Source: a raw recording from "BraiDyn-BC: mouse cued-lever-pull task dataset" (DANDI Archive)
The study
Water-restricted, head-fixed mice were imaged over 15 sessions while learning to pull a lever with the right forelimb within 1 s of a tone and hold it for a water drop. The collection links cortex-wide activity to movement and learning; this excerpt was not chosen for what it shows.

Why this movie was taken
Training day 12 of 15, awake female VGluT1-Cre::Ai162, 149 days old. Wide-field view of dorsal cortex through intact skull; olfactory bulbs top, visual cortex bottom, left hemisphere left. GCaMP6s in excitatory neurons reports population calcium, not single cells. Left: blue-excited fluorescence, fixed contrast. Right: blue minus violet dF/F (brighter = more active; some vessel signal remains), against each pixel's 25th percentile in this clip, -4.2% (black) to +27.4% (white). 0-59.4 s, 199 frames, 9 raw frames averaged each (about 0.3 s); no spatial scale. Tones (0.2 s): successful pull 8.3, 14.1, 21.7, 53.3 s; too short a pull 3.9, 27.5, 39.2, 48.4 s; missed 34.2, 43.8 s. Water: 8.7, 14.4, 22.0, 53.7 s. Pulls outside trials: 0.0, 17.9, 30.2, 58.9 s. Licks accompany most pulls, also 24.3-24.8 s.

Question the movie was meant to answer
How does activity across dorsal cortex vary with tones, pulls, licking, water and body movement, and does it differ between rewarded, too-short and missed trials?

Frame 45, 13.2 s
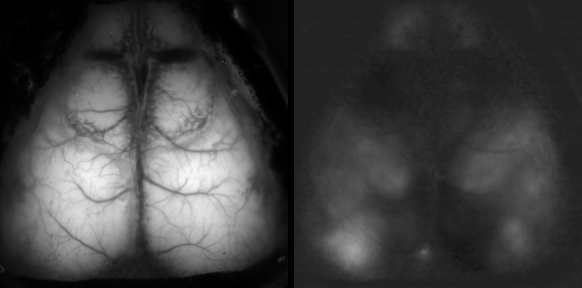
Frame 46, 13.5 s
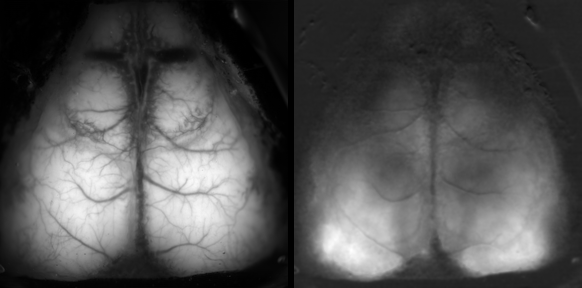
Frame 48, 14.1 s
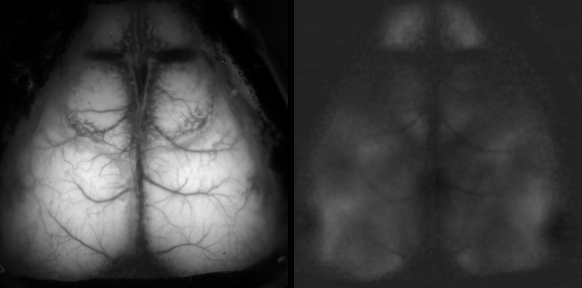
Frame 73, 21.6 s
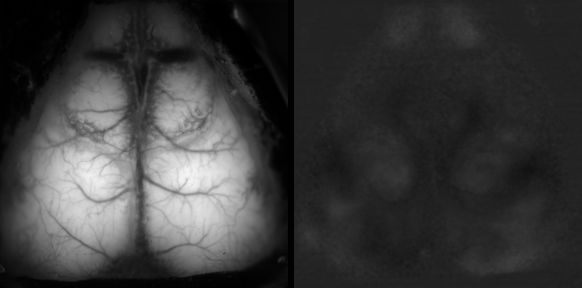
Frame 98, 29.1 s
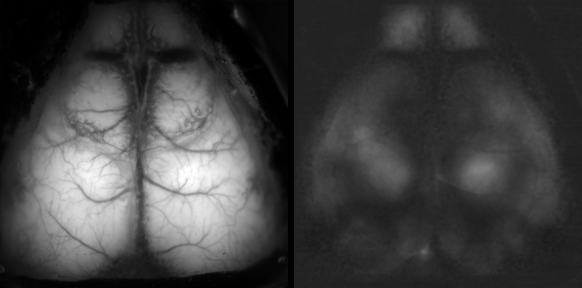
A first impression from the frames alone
Fast posterior eruptions that spread widely but largely spare the limb areas. Frames: at 13.5, 30.0-30.3 and 46.5 s visual cortex and its neighbours brighten in both hemispheres within about one 0.3 s sample, while the limb areas stay near their earlier level and appear as rounded gaps with fairly sharp edges. At 30.3 s the gap is flanked by bright medial frontal cortex as well as posterior cortex, so a wave spreading evenly across the surface fits poorly. Notes: the signal is present in raw fluorescence and falls within about 0.6 s. Established knowledge: blood-volume signals are usually slower. Inference: a shared input (eye opening, blink, light, brainstem or thalamic drive) or a spontaneous synchronous event recruits one network while limb cortex is left out or inhibited. An abnormal hypersynchronous event in this GCaMP line is less likely but not excluded.

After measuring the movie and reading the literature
Brief visual-cortex flashes skip the limb cortex
In one minute from one awake, head-fixed mouse, the visual areas on both sides of the brain lit up briefly 15 times and in 11 of these the limb areas barely rose or fell; the strongest three also spread to midline and side areas, and the cause, perhaps an eye or face movement, could not be tested here.

What could not be tested comes first: there is no eye or face video, no 30 Hz frames and no field-potential recording here, so the cause is open.

The observation holds. At 13.5, 30.0 and 46.5 s, V1 on both sides rises by 13-20 points of dF/F in one 0.3 s sample while the limb region rises by 0.9-3.2 points. Retrosplenial, lateral and medial frontal cortex rise by 5-14 points. The events are in raw fluorescence, are not mirrored in a coarse violet estimate, and are mostly over within 0.6 s. Averaging nine frames hides true width and order but cannot create the gap.

They belong to a range: 11 of 15 bilateral V1 surges in this minute spare limb cortex; some stay in V1, others spread. The 30 s example is confounded by a lever pull at 30.2 s. Gap edges are gradients, with what looks like a vein giving a crisp line.

One trap: the image jumps 0.13-0.3 px exactly at the events, like a twitch. Brightening a still reference by each event's map gives a registration error of the same size and opposite sign, so motion correction most likely created it.

Repetition is limited. The same mouse shows one stronger event 11 days earlier with a similar map. In the three other awake movies only 9 of 34 V1 surges spare limb cortex, the two other mice lack the same map, and V1 and limb changes are usually correlated. None of 18 surges under anaesthesia qualifies, though one slow flash response there was V1-dominated, which suggests that visual drive alone may leave limb cortex out.

My best explanation, inferred, is spontaneous or eye/face-movement-linked visual-network activity, about 62%. The task ran in darkness with a light shield. Saccades and small face movements are linked to mouse V1 activity without visual input, and bilateral activity in still mice is known. Low movement is supported in one of four movies only. Inhibition of limb cortex is not needed and not excluded.

An abnormal synchronous event is the main rival, about 18%: the broad events are the tallest, narrow peaks, but published ones favour somatosensory, motor and frontal cortex, and the sizes here are graded.

The source passages read do not report this. It is a new case of a known kind, in one mouse on two days. The deposited eye and face videos would decide.

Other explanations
1. Abnormal hypersynchronous (interictal-like) event: about 18%, raised on checking. For: 13.5 and 46.5 s are the two most prominent cortex-mean peaks of the movie (13.3, 14.3) and narrow (0.80, 0.63 s); day 5's 39.9 s is also tall and narrow (11.1, 0.57 s) where that movie's other peaks of 9 or more are 1.5-2.9 s wide. Bilateral, >10%, dips after two. Against: published events favour somatosensory/motor/frontal cortex and are usually weaker or rarer in visual cortex; sizes here are graded; V1-only surges exist; the broad ones occur 3 and 1 per minute, below the published >0.1/s. One minute at 0.3 s cannot establish or exclude a cluster. Ai162 is not in the table read.
2. Light or eye opening: about 11%. For: V1 focus; in the other anaesthetised mouse a flash at 3.8 s gave a V1-dominated response with little limb change (a check plot), though slower. Against: darkness, light shield and filled eye gaps; no background step (0.0-0.1%). In the same mouse's anaesthetised movie V1 spots were already visible in the frame before the logged flash, so that flash is not a clean control.
3. Awake hippocampal-ripple or other internal event: about 5%. V1 dominates here; ripple papers seen as abstracts only.
4. Haemodynamic, motion, averaging or display artefact: about 4%. See raw, violet and registration tests.
5. Active inhibition of limb cortex, as an addition to any of these: untested.

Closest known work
Nearest opened: PMC6510533 (passages): bilateral ongoing widefield activity in mice holding still without eye movement, across several areas. Same: bilateral, no overt movement, task mice. Differs: bilateral correlation strongest near the midline and in S1; no V1-dominated events sparing limb cortex in the passages read. Left as new: only this layout, in one mouse on two days.
PMC10506534 (opened, passages): saccade-responsive cells across mouse visual areas, also with a grey screen, judged motor rather than visual; includes TIGRE 2.0 reporters. Differs: two-photon cells, no dorsal map, not darkness.
PMC9905016 (opened, passages): small whisker/snout movements precede V1 activity by tens of ms, also spontaneously. Differs: no cortical map.
PMC13326863 (opened, passages): spontaneous whisk/twitch events with pupil dilation; auditory cortex.
PMC5604087 (opened, passages): interictal-like events in GCaMP6 lines; brief, bilateral, >10%; other lines, mainly somatosensory/motor/frontal.
PMC5328594 (opened, passages): spontaneous cortical motifs follow anatomical networks; this motif not described in passages read.
PMC12894671 (opened, passages): V1 5-Hz voltage bouts; evoked ones co-occur in retrosplenial cortex only.
PMC9876570, PMC7096182, PMC4458613: not opened, abstracts only.

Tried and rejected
- Head movement: shifts at the event frames looked like a twitch but are reproduced by registration bias simulated from brightening alone. This removes the evidence for motion; it does not show the mouse was still.
- First whole-frame shift test reported at most 0.04 px and missed these shifts.
- 'No distinct prominence/width cluster': withdrawn. The broad events are tall and narrow; the clip is too short to decide.
- 'Lost under anaesthesia': narrowed. 0/12 and 0/6 surges qualify, but these are mostly cortex-wide fluctuations, and the slow flash response at 3.8 s in rec_16131090 is V1-dominated and falls outside the detector.
- Flash in rec_16131050 as a control: withdrawn, V1 spots precede it.
- Low-movement bias: 1 of 4 movies.
- Averaging and projection: 9 raw frames per sample hide order and true width, so 'within one sample' is only an upper bound near 0.3 s. The view is a scattering surface projection and could blur edges or leak light into the limb region, but would fill the gap, not create it. The 25th-percentile baseline shifts levels, not the frame-to-frame rises. A one-minute excerpt of a 30 min session says nothing about session rate.
- Region labels are by eye and pull responses, not atlas-registered; thresholds (>5%, <0.3) were chosen by me after seeing the data.
- Rotational-dynamics preprint: no match in text available.

